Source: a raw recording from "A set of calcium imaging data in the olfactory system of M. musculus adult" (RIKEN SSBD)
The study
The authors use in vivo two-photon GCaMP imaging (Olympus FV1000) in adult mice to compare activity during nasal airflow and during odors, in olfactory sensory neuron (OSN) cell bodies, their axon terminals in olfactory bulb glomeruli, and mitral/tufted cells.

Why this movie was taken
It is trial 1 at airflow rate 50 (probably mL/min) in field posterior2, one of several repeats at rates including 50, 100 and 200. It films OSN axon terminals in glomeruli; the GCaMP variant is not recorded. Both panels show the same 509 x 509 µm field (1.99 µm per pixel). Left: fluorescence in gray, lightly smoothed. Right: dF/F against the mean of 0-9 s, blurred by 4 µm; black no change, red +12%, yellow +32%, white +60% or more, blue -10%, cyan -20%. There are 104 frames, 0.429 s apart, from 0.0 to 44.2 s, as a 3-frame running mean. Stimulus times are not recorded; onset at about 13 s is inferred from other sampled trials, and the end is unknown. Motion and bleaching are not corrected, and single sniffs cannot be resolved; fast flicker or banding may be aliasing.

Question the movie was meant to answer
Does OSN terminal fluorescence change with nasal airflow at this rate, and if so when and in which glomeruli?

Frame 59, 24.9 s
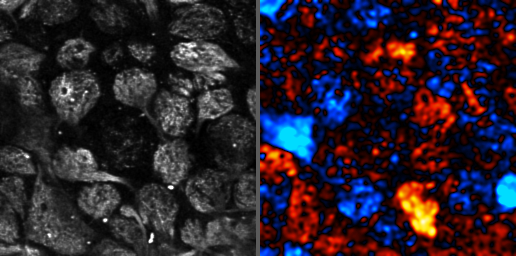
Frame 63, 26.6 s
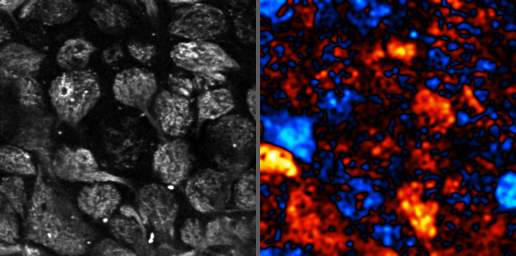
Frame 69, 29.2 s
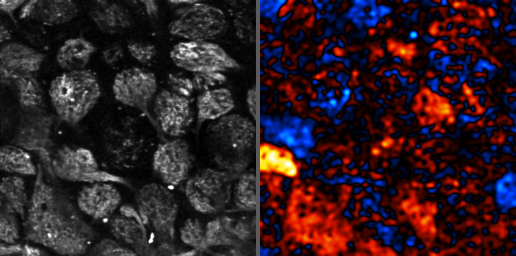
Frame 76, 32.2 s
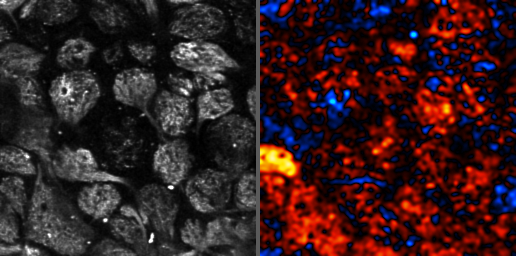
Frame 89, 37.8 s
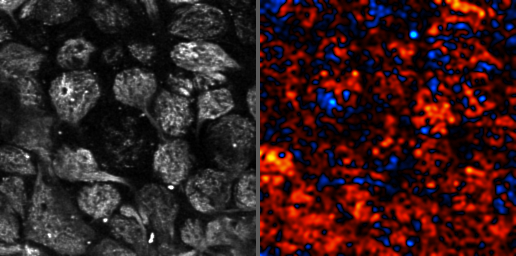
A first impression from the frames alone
A late glomerulus: slightly suppressed during the main response, then switched on near 24 s with a long, slowly fading calcium rise. Frames: the territory is patchily below baseline at 16.3-21.5 s, near baseline by 23.6 s, positive as a whole at 24.9 s, and about 30-50% at 26.2-29.2 s. It fades over more than 10 s. It switches on while the tapering glomerulus drops more steeply and while the territory touching it above is still near -20%. Established: common GCaMPs clear within a second or two, so a plateau this long needs continued calcium entry. Inference: an airflow OFF response or rebound from suppression in one receptor channel. An OFF response in OSN terminals, rather than in mitral/tufted cells, would be notable because it points to the sensory neuron or its presynaptic control. Delayed odor, valve-off contamination or changed breathing could give the same signal.

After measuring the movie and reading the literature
One glomerulus switches on when nasal airflow probably ends
In one field of a living mouse's smell centre, one cluster of nose-neuron endings is mildly quieted during a stream of air and then brightens for about ten seconds around the time the air appears to stop, in all six recordings examined.

The test that would settle the cause, changing airflow duration, cannot be run on these files, and no valve, breathing or odor signal comes with them. What follows separates what is seen from what is inferred.

Seen. Olfactory sensory neurons send axons to glomeruli, normally one receptor type each (established knowledge). In this field one left-edge glomerulus dips during the main response and rises late. In 50_1 it reaches -14%, then +69% at 27.9 s, and takes 9 s to fall to half its peak. The same sequence appears in 6 of 6 movies at rates 50, 100 and 200. At rates 50 and 100 (5 of 5) its late level exceeds every one of roughly 2,850 same-shaped patches elsewhere; at 200 it does not, because other glomeruli are still bright, and only its time course identifies it. Drift is tiny within 50_1, the surround barely changes and the texture is preserved. The running mean can shift timing by about a frame but cannot make this.

Inferred. The stimulus end is not recorded. At rate 200 the tapering glomerulus holds a plateau and drops at 23.2-23.6 s however it is fitted; the late glomerulus turns upward at a median of 23.8-24.5 s in all six. I therefore favour locking to airflow offset, at about 80%. Against this, turning points of the tapering and suppressed territories depend on the fitting window in the other movies, two trials recover partly before the break, and duration never varies, so a fixed delay from onset remains possible.

"Rebound from suppression" is not sufficient. Of 10 segmented units suppressed in all six movies, only this one overshoots in all six; 0 of the other 9 do, though several were more deeply suppressed. Something particular to this channel is needed: pressure sensitivity, receptor pharmacology, presynaptic control, or a trace odor that matters when flow stops. None was tested. The plateau is 3-4 times slower than decay in the tapering glomerulus, so the indicator alone is unlikely to explain it; continued calcium entry is plausible but unmeasured.

Its resting signal also doubles from 50_1 to 200_2, but the texture changes too (r=0.68), so a plane shift is possible. For the same reason I make no claim about flow dependence.

The record has no paper and the likely source, Iwata and colleagues 2017, could not be opened. The nearest paper opened, PMC6768483, shows lateral-bulb OSN glomeruli quieted by clean air and strongly activated when vacuum resumes. Mitral/tufted OFF responses are also known (PMC13066794). What is left as new is a prolonged, single-glomerulus rise in sensory terminals after airflow, in one field. Airflow steps of 5, 10 and 20 s, with a photoionization detector and a breathing trace, would decide it.

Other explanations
1. Odor or contaminant clearing, valve-off odor, or relief from a high concentration acting on one sensitive receptor: about 30%. For: slow, long, repeatable, essentially one glomerulus. Against: suppression comes first. Not excluded.
2. Changed breathing or pressure at flow offset driving a mechanosensitive channel: a version of the best explanation, inseparable here. Precedent: PMC6768483.
3. Fixed-delay response triggered by onset: about 15%. For: duration never varies, and the latency is nearly constant (about 10.5-11 s after onset). Against: it coincides with the sharp fall of the tapering glomerulus at rate 200.
4. Release of GABAB or D2 presynaptic inhibition: a mechanism within the OFF explanation, about 20%, untested; 0 of 9 other suppressed units overshoots.
5. Motion, focus, bleaching, hemodynamics or display: about 2%. Evidence against; repeats 6 of 6.

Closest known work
PMC6768483 (opened): the nearest. OMP-GCaMP6f OSN glomeruli in freely breathing mice. Same: OSN terminals, clean air only; a ventral lateral-bulb glomerulus loses most activity during air delivery and is strongly activated when vacuum resumes (up to 3 times room-air breathing), attributed to pressure. Half of lateral glomeruli also respond more to odor removal than onset at low concentration. Differs: wide-field, air/vacuum switch, breath-linked signals, reported absent in dorsal bulb, no 10-s plateau in the passages read.
PMC13066794 (opened): mouse mitral/tufted OFF responses including rebound after suppression; says sensory activity largely ceases after odor offset. Differs: postsynaptic, odor.
PMC6397952 (opened): M/T ON/OFF selectivity to concentration change; not OSN.
PMC13116878 (opened): airflow-driven basal activity; cites airflow responses in about 50% of glomeruli; no OFF response in passages found.
PMC7335155 (opened): inhibitory OSN odor responses; no OFF found.
PMC3027679 (opened): nasal flow and M/T activity; no OFF found.
PMC9352350, PMC8270923, PMC4585128 (opened): keyword search only, nothing on OFF.
What is left as new: a prolonged, single-glomerulus post-airflow rise in OSN terminals, seen with two-photon imaging.

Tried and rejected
Motion, bleaching, saturation and bleed from the bright neighbour: rejected.
Slow indicator as sole cause: unlikely, since decay elsewhere in the field is 3-4 times faster; GCaMP variant unknown.
General rebound: rejected, 1 of 10 suppressed units.
"Only this glomerulus rises": narrowed. Of 95 segmented units, 11 end more than 5% above baseline in all six, mostly ones not suppressed earlier. Small spots in the dark central territory also dip and rise in most movies, near threshold. At a 15% threshold the late unit just fails (200_2: +15%).
Same break time in three classes as proof of offset: weakened, because the fits depend on the window outside 200_2.
Smaller response at rate 200 as a dose effect: not claimed. Baseline doubled and trough-to-peak in raw units is similar (33-43 against 36); one movie.
My earlier "fourfold longer" compared unlike measures and is replaced by peak-to-half times.

